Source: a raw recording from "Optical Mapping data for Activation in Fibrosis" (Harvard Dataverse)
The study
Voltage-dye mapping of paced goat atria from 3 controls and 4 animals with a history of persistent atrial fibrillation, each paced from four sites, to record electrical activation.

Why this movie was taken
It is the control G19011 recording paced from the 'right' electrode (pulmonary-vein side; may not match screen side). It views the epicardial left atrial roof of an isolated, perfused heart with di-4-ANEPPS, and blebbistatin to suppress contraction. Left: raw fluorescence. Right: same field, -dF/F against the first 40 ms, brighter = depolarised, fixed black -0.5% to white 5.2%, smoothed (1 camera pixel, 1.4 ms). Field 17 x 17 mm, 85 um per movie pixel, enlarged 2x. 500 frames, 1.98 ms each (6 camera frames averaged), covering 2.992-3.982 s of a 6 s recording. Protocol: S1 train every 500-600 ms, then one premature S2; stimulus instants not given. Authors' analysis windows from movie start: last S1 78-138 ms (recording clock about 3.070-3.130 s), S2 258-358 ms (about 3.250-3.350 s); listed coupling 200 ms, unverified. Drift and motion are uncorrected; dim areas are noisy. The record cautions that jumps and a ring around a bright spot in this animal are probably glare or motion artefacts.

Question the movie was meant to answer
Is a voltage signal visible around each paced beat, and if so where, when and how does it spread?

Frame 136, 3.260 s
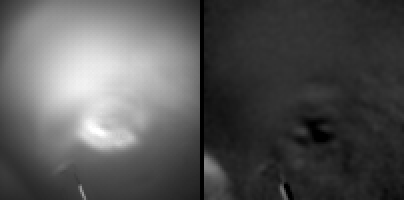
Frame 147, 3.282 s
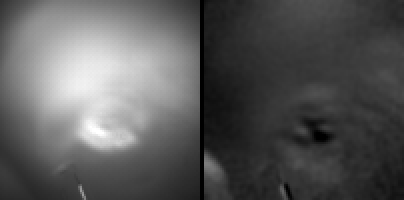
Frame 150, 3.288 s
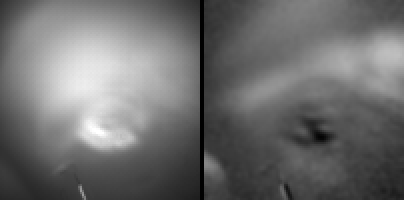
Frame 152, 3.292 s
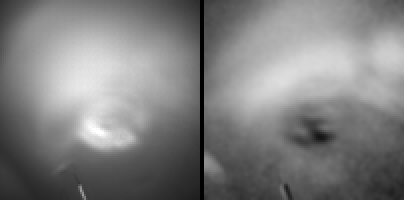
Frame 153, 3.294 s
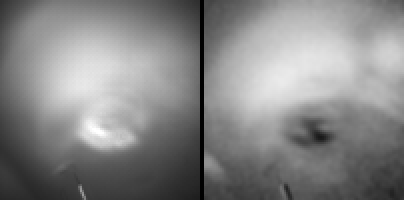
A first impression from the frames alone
The muscle that looks most recovered before S2 borders or overlaps the muscle that conducts S2 most slowly. Seen: from about 3.246 to 3.282 s the margin on the wire side is darker than the rest of the roof, so by the optical signal it has returned closest to baseline. The S2 band then stops short of this side at 3.288 s, whereas the S1 band reaches it at 3.091 s. The adjoining limb fills last (3.302-3.307 s), with the notes' estimate falling from about 1.5 m/s (S1) to 0.8 m/s (S2). Known: premature slowing usually follows incomplete voltage and sodium channel recovery. Inference: if the dark margin is truly repolarised, simple voltage refractoriness is a poor explanation. Source-sink mismatch, weak coupling, a fibre-direction change, post-repolarisation refractoriness or a still-depolarised deeper layer become candidates. This would be a rate-dependent slow zone in a control atrium.

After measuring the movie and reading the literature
Dark atrial edge is not the slow-conducting limb
In one control goat atrium, none of the muscle that looked darkest just before an early beat was the muscle that beat crossed most slowly, although a different recovery measure, action potential length, does place early recovery in the slow strip.

Two tests did not come out my way. A motion cause for the dark edge was not shown: registration there is uninformative, and the edge does not follow its moving neighbour between beats (-0.12). And when recovery is measured by action potential duration rather than darkness, the first reader's idea partly survives, in a different place.

The first reader joined a dark edge, seen before the premature beat, to the limb that beat crosses most slowly. Both exist in this one control recording. Just before S2 the left margin reads -0.16% and the roof +0.46%. Lower roof to limb tip takes about 3.5 ms in S1 and 7.5 ms in S2, and the tip's S1-to-S2 interval is about 4 ms longer than the roof's. Noise (at most 0.22 ms) and frame phase (at most 0.09 ms) cannot make that. The speeds are about 0.95 and 0.44 m/s, lower than quoted.

They are not the same muscle. Of the 304 darkest pixels in the left roof and limb, 0 are among the most delayed and 0 among the slowest, with a gap of about 1 mm. Because both patches are smooth blobs, a shifted-map null gives zero overlap about 22% of the time, so this shows separate places and nothing more. At looser cuts they touch. The margin itself is only 0.2 ms later than the lower roof.

Darkness and action potential length disagree. By residual signal, less recovered muscle is later (rho 0.40). By APD50, muscle that recovers sooner is later (rho 0.49), and 217 of 304 shortest-APD50 pixels are among the slowest in S2 (APD70: 174 of 304). Yet only 7 and 3 of 304 are among those slowing most relative to S1. That fits a strip that is slow anyway, as the tip is in S1 (0.47 m/s), better than a newly exposed refractory zone, but fibre direction, narrowing, coupling and optical mixing are untested. The tip's broad S2 upstroke (15.8 ms) keeps mixing open.

It does not repeat. In four other usable animals darkest pixels fall among the slowest at 0-9% and shortest-APD70 pixels at 0-7%, against 15% by chance; for delay, 2 of 4 exceed chance by either measure.

Lange 2021 (PMC8496790), the nearest paper opened, reports slow-area fractions, no significant S2 increase in controls and unknown fibre direction, but describes no recovery map. What is new is one small, conflicting pixel comparison in one animal. The slowing is of a known kind; its cause is untested.

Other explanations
A. Incomplete recovery at the tip. For: +0.37% above the drift line, DI70 67 ms versus 72 at the margin and 76 in mid-limb; by residual level, less recovered means later (rho 0.40). Against: roof is equally unrecovered and not delayed; by APD50 the relation reverses (shorter APD, later: rho 0.49). About 0.2.
B. Early-recovering muscle that still conducts slowly (the first reader's idea moved to the limb). For: 71% and 57% overlap by APD50 and APD70 with slowest S2 CV. Against: only 1-2% overlap with CV2/CV1; 0 of 4 other animals. About 0.2. Post-repolarisation refractoriness or a depolarised deep layer within this cannot be tested with one epicardial channel.
C. Optical mixing, curved front or motion broadens the tip upstroke. For: S2 rise 15.8 versus 10.2 ms; interval 198.5 ms at 10% and 204.1 at 90%. Against: the shift is graded along the limb. About 0.15.

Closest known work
Nearest opened: PMC8496790 (full text). Same data; reports slow-area fractions and their S2 change, not significant in controls, and direction dependence. It cites Spach for transverse slowing at 100-300 ms coupling (Spach not opened). Left as new: only the pixel comparison of recovery with S2 speed in one control, which gives opposite answers by residual level and by APD.
PMC5612260 (passages opened): coupling- and direction-dependent left atrial delay in paroxysmal AF patients with normal voltage; contact electrograms, no local repolarisation map.
PMC5998385 (passages opened): local S1-S2 CV restitution in human left atrium; contact mapping and modelling.
PMC11632273 (passages opened): direction and extrastimulus change fractionated-potential sites; no optical recovery.
PMC7264405 (passages opened): motion artefacts in optical mapping and their effect on late APD; rabbit ventricle.

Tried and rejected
Rigid registration: returns exactly 0 on the featureless margin, so uninformative. Margin versus neighbouring mover: no correlation between beats, so a motion cause is not shown. Independent-pixel chance (46 px expected) was replaced by a shifted-map null, which weakens the zero overlap to P 0.22-0.23. DI70 contains the interval by construction, so its overlaps (36% with interval, 64% with slow CV2 in the limb region; 39%, 53%, 62%, 0% with interval in the others) are not used as proof; reported because they oppose my reading. Wider mask (a1 > 2.5): 20-30% cuts give about chance to raised overlap (247/234, 675/526 observed/expected), 10% cuts below chance. Projection and averaging: six-frame averaging and 1.4 ms smoothing treat both beats alike and phase bias is at most 0.09 ms, so they cannot make a 4 ms shift; depth integration and blur could shape the tip upstroke. The 1 s excerpt fixes the baseline to its first 40 ms and the signal drifts about +0.3%; drift-corrected maps gave the same 10-20% overlap result.

